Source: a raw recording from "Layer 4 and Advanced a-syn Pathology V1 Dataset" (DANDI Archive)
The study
Alpha-synuclein preformed fibrils, which seed Lewy-like aggregates, were injected into mouse primary visual cortex (V1), and neuronal calcium was imaged there in vivo, in layer 4 at 3-6 months and, in other mice, at 11-13 months after injection.

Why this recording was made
It is one of many, a spontaneous activity run (spont01) from live Thy1-jRGECO1a mouse 1181, 11 months after injection. The file does not say whether this mouse got fibrils or was a control. jRGECO1a is a red calcium indicator in excitatory neurons; it brightens when they fire and does not label aggregates. Two-photon imaging at 10 frames per second. Left: fluorescence at one fixed contrast. Right: the same field as rise above each pixel's 30th percentile in this clip, black 0% to white +40%; fine speckle is noise and embossed edges are tissue motion. The clip is an excerpt (raw frames 1443-2042 of 3000) running 0 to 59.6 s in 150 frames, each averaging 4 raw frames, so brief events are blurred. Frames were rigidly aligned (shifts up to 3 px) and smoothed in time and space. No scale is recorded; the view may be rotated or mirrored. Nobody chose it for its content; it may be uneventful.

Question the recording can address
Does fluorescence change during the run, and if so where, when and in how many places?

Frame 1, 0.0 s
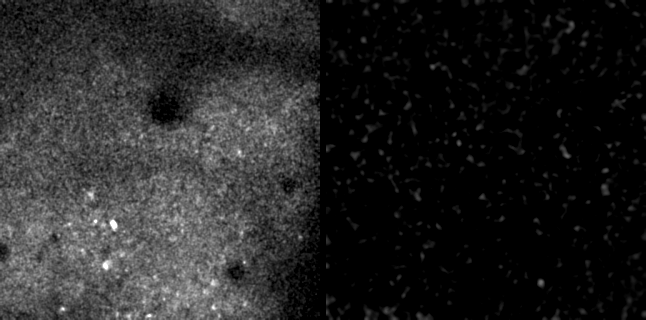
This is the visual cortex of a living mouse, where excitatory neurons carrying jRGECO1a sit in a dense felt of dendrites, axons and synapses, the neuropil. When a neuron spikes, voltage-gated channels admit calcium, the indicator binds it and brightens, then dims as pumps and exchangers clear the calcium, with a half-decay of only about 0.11-0.18 s in visual cortex neurons of Thy1-jRGECO1a lines [PMC6181368]. With no stimulus, any firing comes from ongoing cortical and thalamic drive, often tied to arousal. The run asks whether, where and how synchronously that happens. In other work, fibril-seeded mice showed more spontaneous activity and synchrony in somatosensory cortex [PMC8643497], but this animal's treatment is unknown.

At this moment the tissue is near its resting calcium level: the rise map holds only weak scattered specks, hard to tell from noise, with no cell-shaped or field-wide increase. Baseline fluorescence comes mostly from diffuse neuropil, and few cell bodies stand out. The round dark gaps are probably blood vessels cut across, which lack indicator, and the broad dim band is probably the shadow of an overlying vessel. The compact bright spots have almost no counterpart in the rise map, so they are not rising now. They could be indicator held in lysosomes, which is known to happen in these mouse lines [PMC6181368], age-related lipofuscin, or bright processes.

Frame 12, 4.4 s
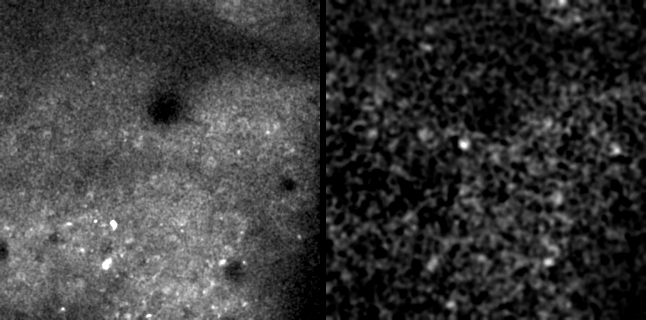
The neuropil brightens broadly over these four seconds. The rise map is nearly empty at 0.8 s, then fills with a weak, patchy increase that is strongest at 4.4 s, when mean fluorescence is about a tenth above its level at the start. The tissue around the large vessel takes part, and its shadow lags only a little, although the map understates rises where tissue is dim. Loosely synchronous input to many axons and dendrites, perhaps with rising arousal, could sum to this. A slow change of focal depth could too.

A compact point just below the large vessel rises by 3.6 s and is still high at 4.4 s, and another appears beside the lower vessel by 4.4 s. They are small for cell bodies, so they are probably bits of dendrite or axon that are firing or have moved into the plane. The second reading gains weight because the steadier puncta brighten together between 0.8 and 2.8 s, as when focus improves, and another spot, raised at 0.8-1.6 s, has vanished by 4.4 s. That spot also shows that not all the bright puncta are steady, as the first note might suggest. No cell body clearly fires.

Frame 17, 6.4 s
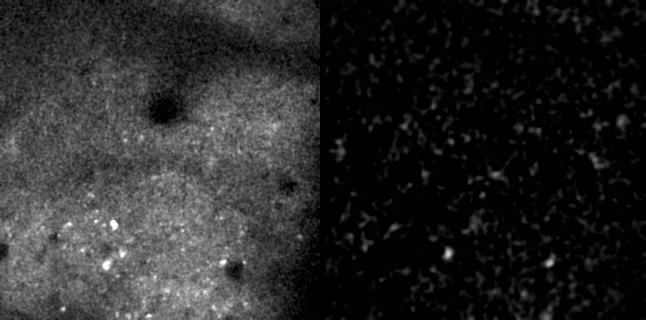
The broad neuropil increase subsides, from widespread at 4.8 s to sparse weak specks by 6.4 s. Calcium clearance after a loose burst of input could produce a fall over about 1.5 s, but so could the focal plane drifting back.

The small points do not follow one time course. The one below the large vessel is gone by 5.2 s. Two near the field edge, beyond the small round vessel, peak one after the other at 4.8-5.2 s and fade by about 6 s, a duration that fits brief calcium transients in dendrites or axons. The point beside the lower vessel persists, and another emerges among the brightest puncta from about 5.6 s, strengthening while the neuropil dims.

That late punctum could be firing or entering focus. The lower vessel darkens meanwhile, which suggests some movement, but the steady puncta as a group keep their brightness through the whole neuropil decline, so a large depth shift is unlikely and clearance is the better reading of the fall. No cell body clearly lights up.

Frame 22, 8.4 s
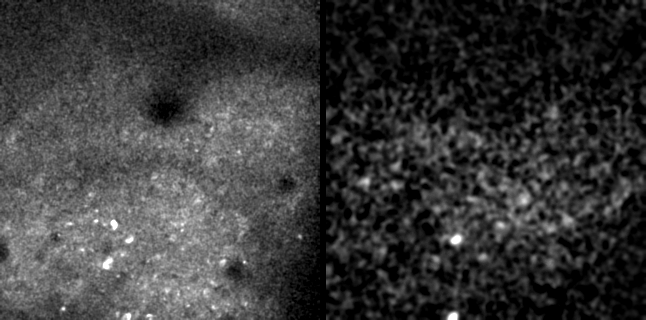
The neuropil rises again, matching its 4.4 s level by 8.4 s, after a quiet 6.8 s. The increase first shows at 7.2 s around the bright puncta and covers most of the lower field by 7.6 s. By 8.4 s it is strongest across the middle, about 9% above baseline, and weakest in the large vessel's shadow. Loosely synchronous input to axons and dendrites would produce this.

The punctum that emerged at 5.6 s fades as a brighter one appears close by at 7.6 s and stays high, while neighbouring bright puncta hold their places, so sideways motion does not explain the exchange. Two neurites taking turns to fire would. A small depth change could too, but the steady puncta as a group keep their brightness, so there is no sign of a general loss of focus. Another spot at the field edge turns on at 7.2 s and persists.

Two fainter points lie roughly in line with the new punctum at 7.6 s, perhaps along one dendrite or axon, and the nearer fades by 8.4 s. No cell body clearly fires.

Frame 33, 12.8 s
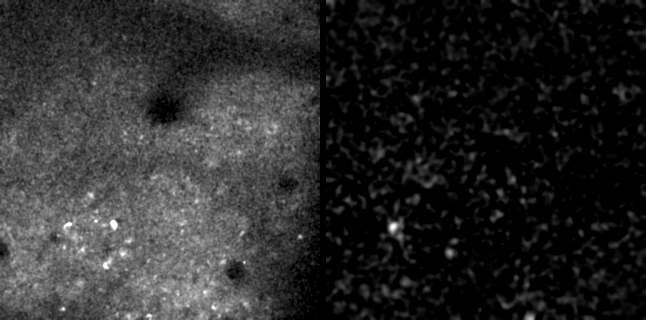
The neuropil increase peaks and then collapses. It is widest at 9.2-9.6 s, about 8% above baseline, when it reaches toward the large vessel's shadow. It falls by 10.4 s, partly recovers at 11.2 s with more weight on the opposite side of the field, and is nearly gone by 12.8 s. Shifting, loosely synchronous input followed by calcium clearance could produce this uneven decline.

The strong punctum from 7.6 s stays high through 10.4 s, then fades over about two seconds. A point beside the lower vessel is bright at 9.2-10.0 s, dips, brightens again at 11.2-11.6 s and is gone by 12.4 s. It thus follows the two neuropil peaks more closely than the other punctum does, as expected if separate dendrites or axons share some of the same input.

At 12.4-12.8 s one member of the bright cluster brightens while some neighbours dim, which a slight shift in depth could explain. The steady puncta as a group keep their brightness through the final neuropil drop, however, so clearance explains that drop better than movement. No cell body clearly fires.

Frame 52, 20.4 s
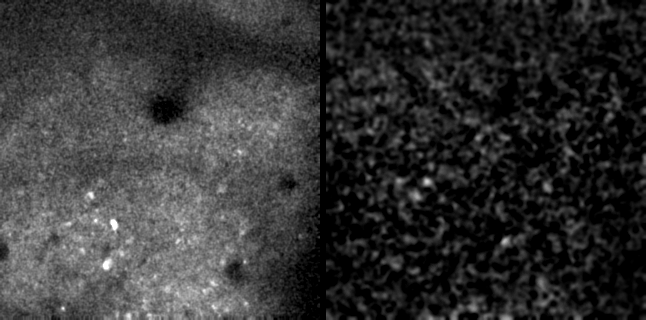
The neuropil makes small, repeated rises of only a few percent. The tissue away from the large vessel's shadow brightens at 15.2 s and is quiet again by 16.8 s. A second rise, more even across the field, comes at 17.6 s and dips by 18.4 s, and a third settles into a weak plateau from 19.6 s. Loosely synchronous input that briefly raises calcium in many processes, cleared between times, would do this.

Three widely separated spots accompany the first rise, at the far field edge, beside the small round vessel and beside the lower vessel, and are gone or much weaker by 16.8 s. The main cluster and vessel outlines change little between 14.0 and 15.2 s, so firing is somewhat more plausible here than for earlier puncta. The spot beside the small vessel is only about a third of that vessel's width, so a bit of dendrite or axon is likelier than a cell body.

Focus does drift afterwards. The steady puncta as a group lose about a tenth of their brightness near 16 s, partly recover as several cluster puncta strengthen at 18.0 s, and lose nearly a fifth by 20.0-20.4 s. The neuropil does not fall with them, so focus alone does not set its level.

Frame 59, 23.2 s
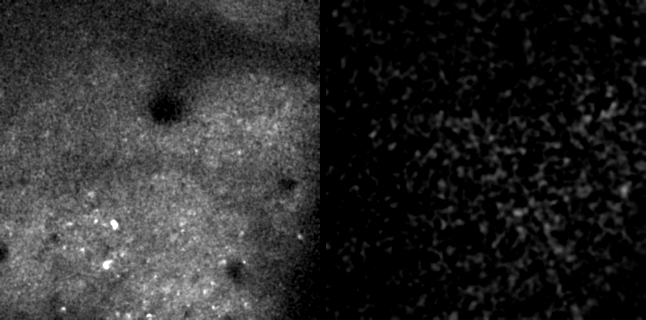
The weak neuropil increase collapses and then starts to rebuild on one side. It still spreads into the large vessel's shadow at 20.8 s, thins by 21.6 s and is almost absent at 22.4-22.8 s. By 23.2 s a faint increase returns through the middle of the field and toward the small round vessel, while the opposite side stays quiet. Calcium clearance followed by a new, uneven burst of input could do this.

The steady puncta regain their brightness by 21.2 s, so the tissue returns to focus first, and most of the neuropil drop comes after that. Movement therefore explains little of it. Meanwhile the cluster punctum nearest the large vessel fades by about 21.2 s, one beside the lower vessel is up at 21.2-22.0 s, and another at the field edge emerges and persists. The first probably reflects the refocusing; the others could be firing.

The spot beside the small vessel brightens at 21.2 s and more faintly near 22.8 s, in the same place that rose at 15.2 s. Repeated firing of one dendrite or axon is plausible, though repeated refocusing is possible.

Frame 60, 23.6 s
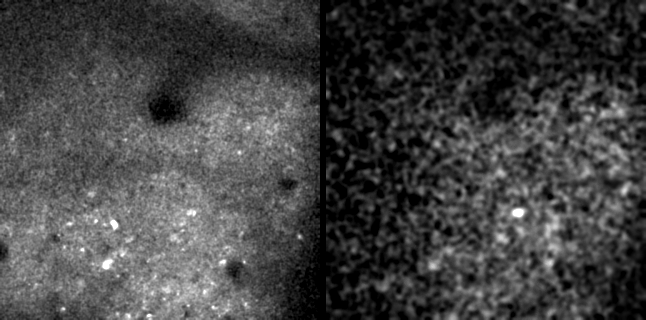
The neuropil's calcium signal climbs sharply: within 0.4 s the weak, one-sided rise of 23.2 s becomes a broad increase through the middle and lower field and beyond the large round vessel, while the far side and the large vessel's shadow rise less. Spiking that reaches many axons and dendrites at nearly the same time would do this, since jRGECO1a rises quickly.

One compact structure between the bright cluster and the small round vessel stands far above the rest. It was only faintly raised at 23.2 s and now appears as two adjoining spots in the fluorescence, too small for a typical cell body and probably parts of one dendrite or axon. Another spot beside the lower vessel brightens more modestly.

The brightest cluster puncta and the vessel outlines barely change, so firing is more plausible here than in the earlier exchanges. A small depth shift could still bring these structures into focus, and one time point cannot show whether they decay like calcium transients.

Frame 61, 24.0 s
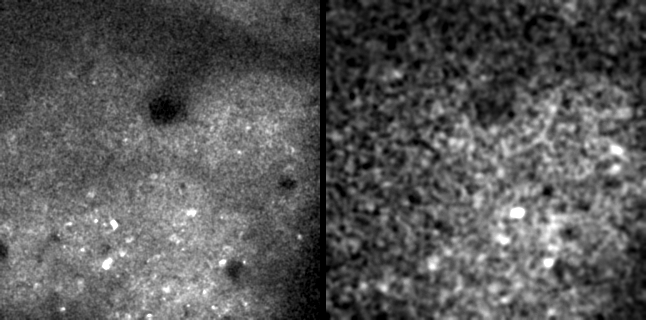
The neuropil's calcium signal is still climbing and spreading. Within 0.4 s the increase strengthens to about 15% above baseline, most between the large and small round vessels, and reaches the quieter far side. The tissue in the large vessel's shadow joins almost fully, at about 13%, though the map makes it look weak because the tissue there is dim. The steady puncta and main bright cluster hold their brightness and place, so near-synchronous spiking across many axons and dendrites is now a better explanation than depth drift.

The compact structure between the cluster and the small round vessel stays high, its two spots nearly merged. A neighbour just below it, the spot beside the lower vessel and two points beyond the large round vessel, near the field edge, have also strengthened. This staggered recruitment fits several processes joining one population burst, though some could still be entering focus.

A thin, forked line rises faintly between the large and small round vessels, possibly a dendrite at its branch point, although single-frame noise can form such lines. Small round patches stay dark amid the brightening, probably unlabelled cells, nuclei or capillaries. No cell body clearly fires.

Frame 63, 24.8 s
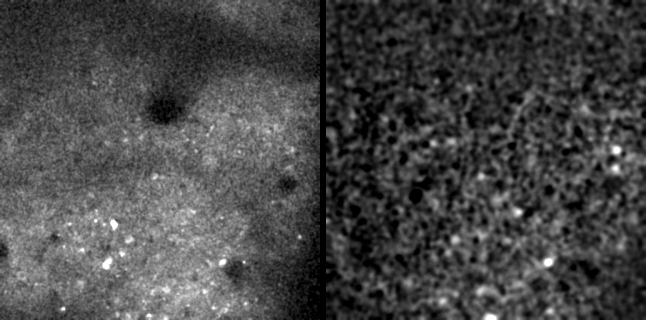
The neuropil's calcium increase decays more slowly than it built. It climbed in about 0.8 s, is still close to its peak at 24.4 s, and by 24.8 s keeps about 60% of it, as high as any earlier rise. The decay is fastest where the burst was strongest, between the large and small vessels, and slowest in the large vessel's shadow. jRGECO1a itself can fade to half within about 0.2 s in such neurons [PMC6181368], so the lingering signal suggests that some processes are still firing while the burst winds down.

The compact two-spot structure falls with it, to a little over half its peak by 24.8 s. This graded decline, following a rise shared with the neuropil, is what a calcium transient should look like, so firing is the better reading. By 24.8 s the lumens of the large and lower vessels look softer, a hint of slight movement, but the steady puncta keep their brightness.

The spots beside the lower vessel and near the field edge persist as the neuropil dims, so they do not simply follow it. The forked line is gone by 24.4 s and was probably noise. No cell body clearly fires.

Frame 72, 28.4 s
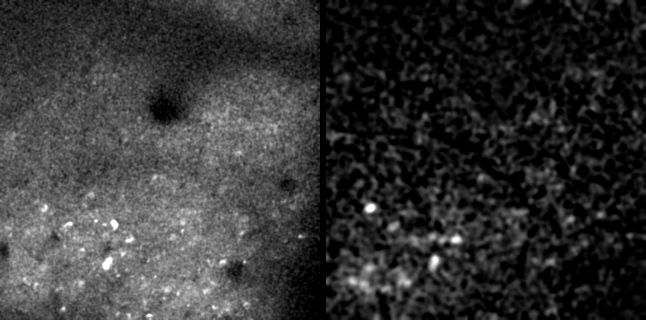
The neuropil does not reach rest after the population burst. It falls to about 5% above baseline by 25.6 s, then climbs into a second broad rise that peaks at 27.6 s at over 8%, first between the large and small vessels and across the middle. At 28.0 s it shifts to the far side, beyond and below the bright cluster, where it reaches about 14%. It then drops below baseline by 28.8 s. Renewed input that recruits one part of the local network after another would produce this.

Small processes take part. One punctum between the bright cluster and the lower vessel appears at 26.0 s, peaks at 26.4-26.8 s and is gone by 28.0 s, a likely calcium transient in a dendrite or axon. At 27.6-28.4 s several puncta within and beyond the cluster brighten together, in step with the tissue around them, which fits local firing.

Slight local movement probably contributes: one of these puncta is elongated and bordered by a dark gap, as when tissue stretches. The steady puncta elsewhere keep their brightness, so a general loss of focus is unlikely. By 28.4 s the diffuse rise has mostly subsided, leaving three strong puncta. No cell body clearly fires.

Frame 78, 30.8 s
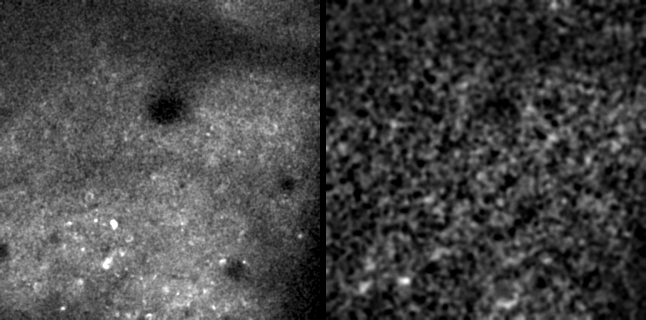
The neuropil falls to its quietest level since before the large burst, then begins another broad calcium rise. The three puncta left at 28.4 s fade together by 29.2 s, in step with the surrounding tissue, as expected if the local activity that raised them has ended. A slight return in depth could add to this.

The new rise is faint at 30.0 s, earliest in and beyond the large vessel's shadow, while the tissue below the cluster stays quiet. It covers most of the field by 30.4 s and reaches about 8% above baseline by 30.8 s. The main puncta hold steady throughout, so loosely synchronous input to many processes is plausible. The 23.6 s burst was led instead by the tissue between the large and small vessels, so the same patch does not lead every time.

At 30.4-30.8 s the small round vessel darkens, and a punctum beyond the cluster brightens by 30.8 s. The punctum could be a neurite joining the rise or entering focus. No cell body clearly fires.

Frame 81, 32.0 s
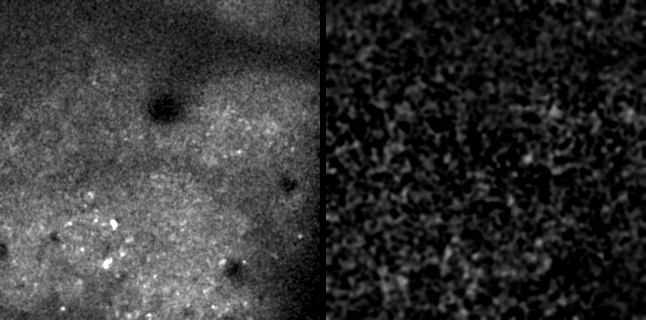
The neuropil's broad calcium rise fades over a second or so. It is still widespread at 31.2 s, falls to about half its peak by 31.6-32.0 s and is weak by 32.0 s. Calcium clearance after a loose population burst gives this smooth time course. The lower vessel is sharply outlined throughout and the steady puncta keep their brightness, so nothing marks a change of focus at the fall.

The punctum that brightened beyond the cluster at 30.8 s and the curved patch below it persist at 31.2 s and fade by 31.6 s, together with the neuropil. They could be processes that joined the burst and stopped with it, or structures that briefly entered the plane. A small spot between the large and small vessels strengthens at 31.6 s and remains as the neuropil quiets, so it does not simply follow the population signal. It is probably a dendrite or axon. No cell body clearly fires.

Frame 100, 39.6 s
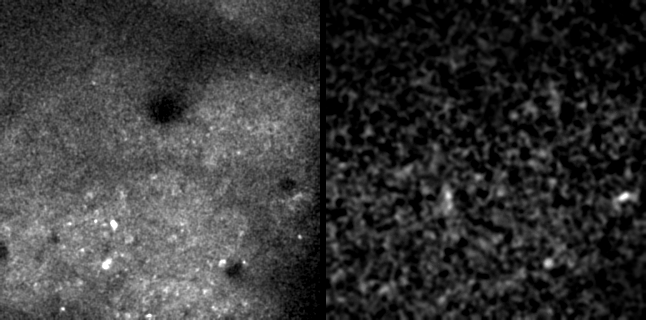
The neuropil quiets, then makes another broad calcium rise. It is near baseline at 33.2 s, apart from a rise near 34.0 s confined to the tissue between the large vessel and the field edge and in the vessel's shadow. From 36.8 s it climbs across the whole field, peaks at 38.0 s at about 6% above baseline, and falls by 38.8 s. Loosely synchronous input building over about a second, then clearing, would do this. A weaker, mid-field increase follows at 39.2-39.6 s.

Small processes change at separate sites. A spot near the field edge, beyond the large round vessel, is strong at 34.0-34.4 s, within the local neuropil rise, and gone by 36.0 s. A pair beyond the cluster, near the field's border, is up at 37.6-38.4 s with the broad rise and gone by 39.6 s. At 39.2-39.6 s a short oblique streak beside the small round vessel, an elongated patch near the cluster and a spot beside the lower vessel are raised. The streak lies where a spot rose at 15.2 and 21.2 s, so one neurite there probably fires repeatedly. Sparse calcium transients in dendrites or axons would fit all of these.

Focus is briefly lost at 34.8-35.6 s, when the steady puncta dim by up to a quarter, and is back by 36.4 s, before the broad rise. No cell body clearly fires.

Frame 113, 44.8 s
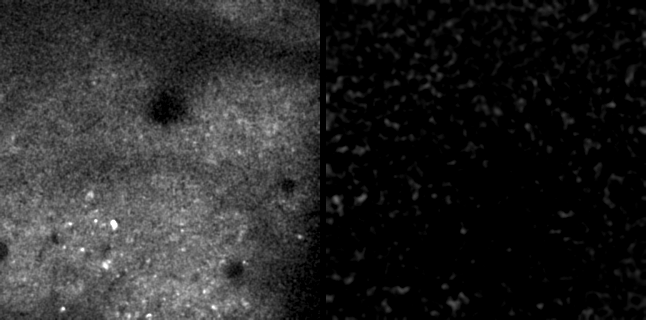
The neuropil drops into a deep lull after one broad, modest rise. That rise builds slowly from 42 s, peaks at 42.8-43.2 s at about 5% above baseline, somewhat stronger on the side away from the small round vessel, and recedes by 44.0 s, first in the lower field. By 44.8 s most of the middle and lower field lies below its reference level, the deepest lull since 22.8 s. A pause in ongoing input, with calcium cleared, would do this. One punctum beside the lower vessel is lost as the neuropil falls, but the steady puncta as a group keep their brightness, so a change of focus is not needed to explain the drop.

The streak beside the small vessel and the patch near the cluster are both gone by 40.4 s, the patch slightly earlier. Such brevity fits calcium transients in neurites. Other sites then take brief turns: two or three near the lower field edge at 41.2 s, a punctum beside the cluster at 42.4-43.6 s, and one at the side border at 44.0 s. No cell body clearly fires.

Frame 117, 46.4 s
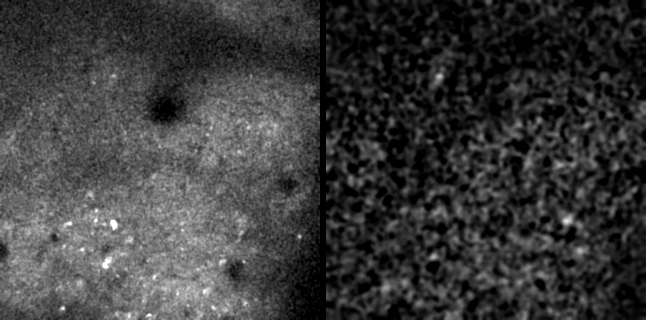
The neuropil leaves its deep lull and climbs into another broad calcium rise. It is still near its lowest level at 45.2 s, recovers patchily at 45.6 s with the middle and lower field lagging, then brightens widely by 46.0 s and further by 46.4 s, when it is about 5% above baseline and still rising. The lower field, last to recover, is then among the strongest, and the side away from the small vessel the weakest. Loosely synchronous input to many axons and dendrites fits, since the steady puncta neither brighten nor fade as a group while the neuropil climbs. In other work, spontaneous neuropil fluctuations in mouse visual cortex are coherent over wide areas [PMC5519560], as here.

Spots beside the cluster and at the lower edge fade by 46.4 s, while two flanking the lower vessel strengthen and one appears near the large round vessel. These are probably neurites, firing or entering focus. No cell body clearly fires.

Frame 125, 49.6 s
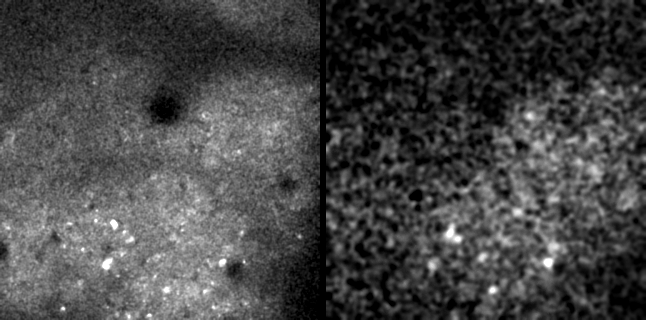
The neuropil keeps rising to a peak of about 8% at 47.2 s and eases only partly, staying 5-6% above baseline through 48.8 s. A lopsided surge then builds on top: it starts in the middle and lower field by 49.2 s and by 49.6 s is strongest between the large and small round vessels, at about 14%, while the opposite flank rises about a third as much. Input reaching one part of the local network more than another would do this.

As the first rise eases, a small group of processes brightens in mid-field, where the neuropil stays highest. A short streak is up at 47.2-47.6 s. One strong spot appears at 47.6 s and stays high through 48.4 s as two neighbours join it in a rough line and the streak dims, and the group is nearly lost by 49.2 s. Calcium transients along one or more neurites, inside a locally active patch, would fit. The steady puncta change little meanwhile, so brief refocusing is less likely.

An adjoining pair appears beside the cluster at 49.6 s while main cluster puncta hold. The spot beside the lower vessel outlasts the mid-field group. No cell body clearly fires.

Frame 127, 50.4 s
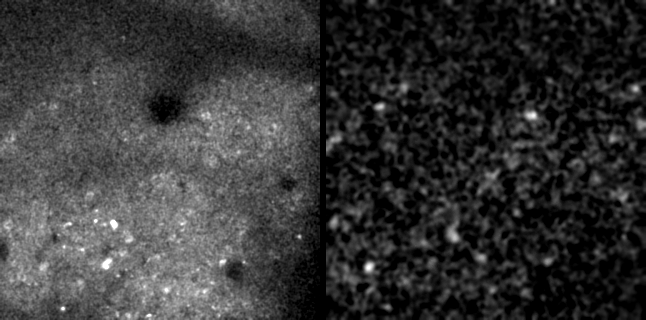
The neuropil's lopsided calcium rise ends within about a second. It weakens modestly by 50.0 s, with most of the remaining signal still between the large and small round vessels, then falls steeply to about 3% above baseline by 50.4 s. Calcium clearance after a brief, uneven burst of input fits this course. The pair beside the cluster and the spot beside the lower vessel dim in step with it, as processes taking part in the same burst would.

Refocusing is not needed to explain the drop: the steady puncta keep their brightness, and the lower vessel becomes, if anything, less dark.

The spot close to the large round vessel instead strengthens by 50.0 s and persists as the neuropil falls, while new spots appear on that vessel's other flank and beyond the cluster. The latter lies where one of a pair rose at 38.0 s, so it may be a neurite that fires again. The others are also probably neurites, firing or newly in focus. No cell body clearly fires.

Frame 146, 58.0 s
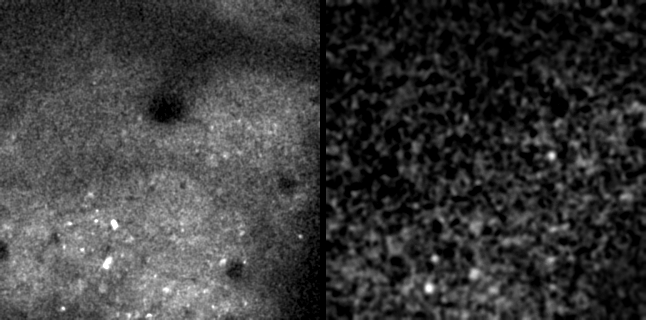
The neuropil sinks into another deep lull, then regains calcium only gradually. The drop is clear by 51.6 s and deepest at 52.0-52.4 s, when the rise map is nearly empty. A weak increase returns by 54.4 s, chiefly in the lower field, spreads to a small peak at 56.0 s, about 4% above baseline, and dips by 56.8 s. It then climbs again, and at 58.0 s it is strongest low in the field and toward the small round vessel. A pause in ongoing input followed by sparse, poorly synchronised firing fits, unlike the sub-second burst at 23.6 s.

Small processes change at separate sites. One cluster punctum is raised at 52.4-53.2 s and a main one at 54.4 s; spots on both sides of the large round vessel appear at 55.6 s and are gone by 56.8 s, in step with the small neuropil peak. These could be brief neurite transients. From about 55.6 s the tissue also jitters slightly sideways, and by 58.0 s that main punctum is elongated with new spots nearby, so movement probably contributes. No cell body clearly fires.

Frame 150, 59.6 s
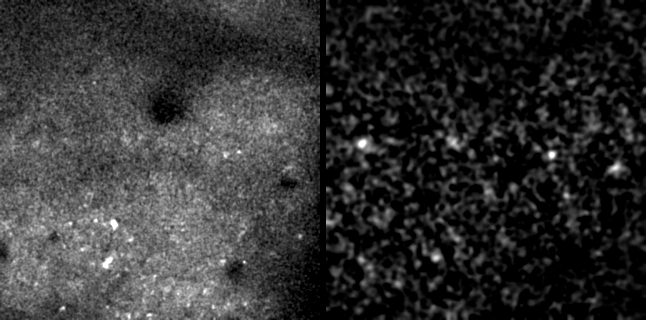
The neuropil's weak calcium rise peaks and subsides. It is highest at 58.4 s, about 5% above baseline and stronger in the lower field, thins by 59.2 s and is sparse by 59.6 s, as expected if loosely synchronous input wanes and calcium is cleared. The small round vessel darkens as this happens and the tissue shifts slightly sideways, but the steady puncta keep their brightness, so movement probably adds little to the drop.

Small processes do not share one time course. The strong spot below the cluster holds through 58.8 s, then fades by 59.2 s. One beside the large round vessel is raised only at 58.8-59.2 s. A spot between the large and small vessels stays up throughout, outlasting the neuropil. New ones emerge late on the side away from the small vessel and against that vessel's edge. Brief neurite transients are plausible, though the last time point is noisier than the rest and the vessel-edge spot could be refocusing.

Across the clip, fluorescence changes repeatedly, in broad neuropil waves and many scattered puncta, while no cell body clearly fires. Movement affects some puncta, but focus was clearly lost only briefly and not in step with the waves.

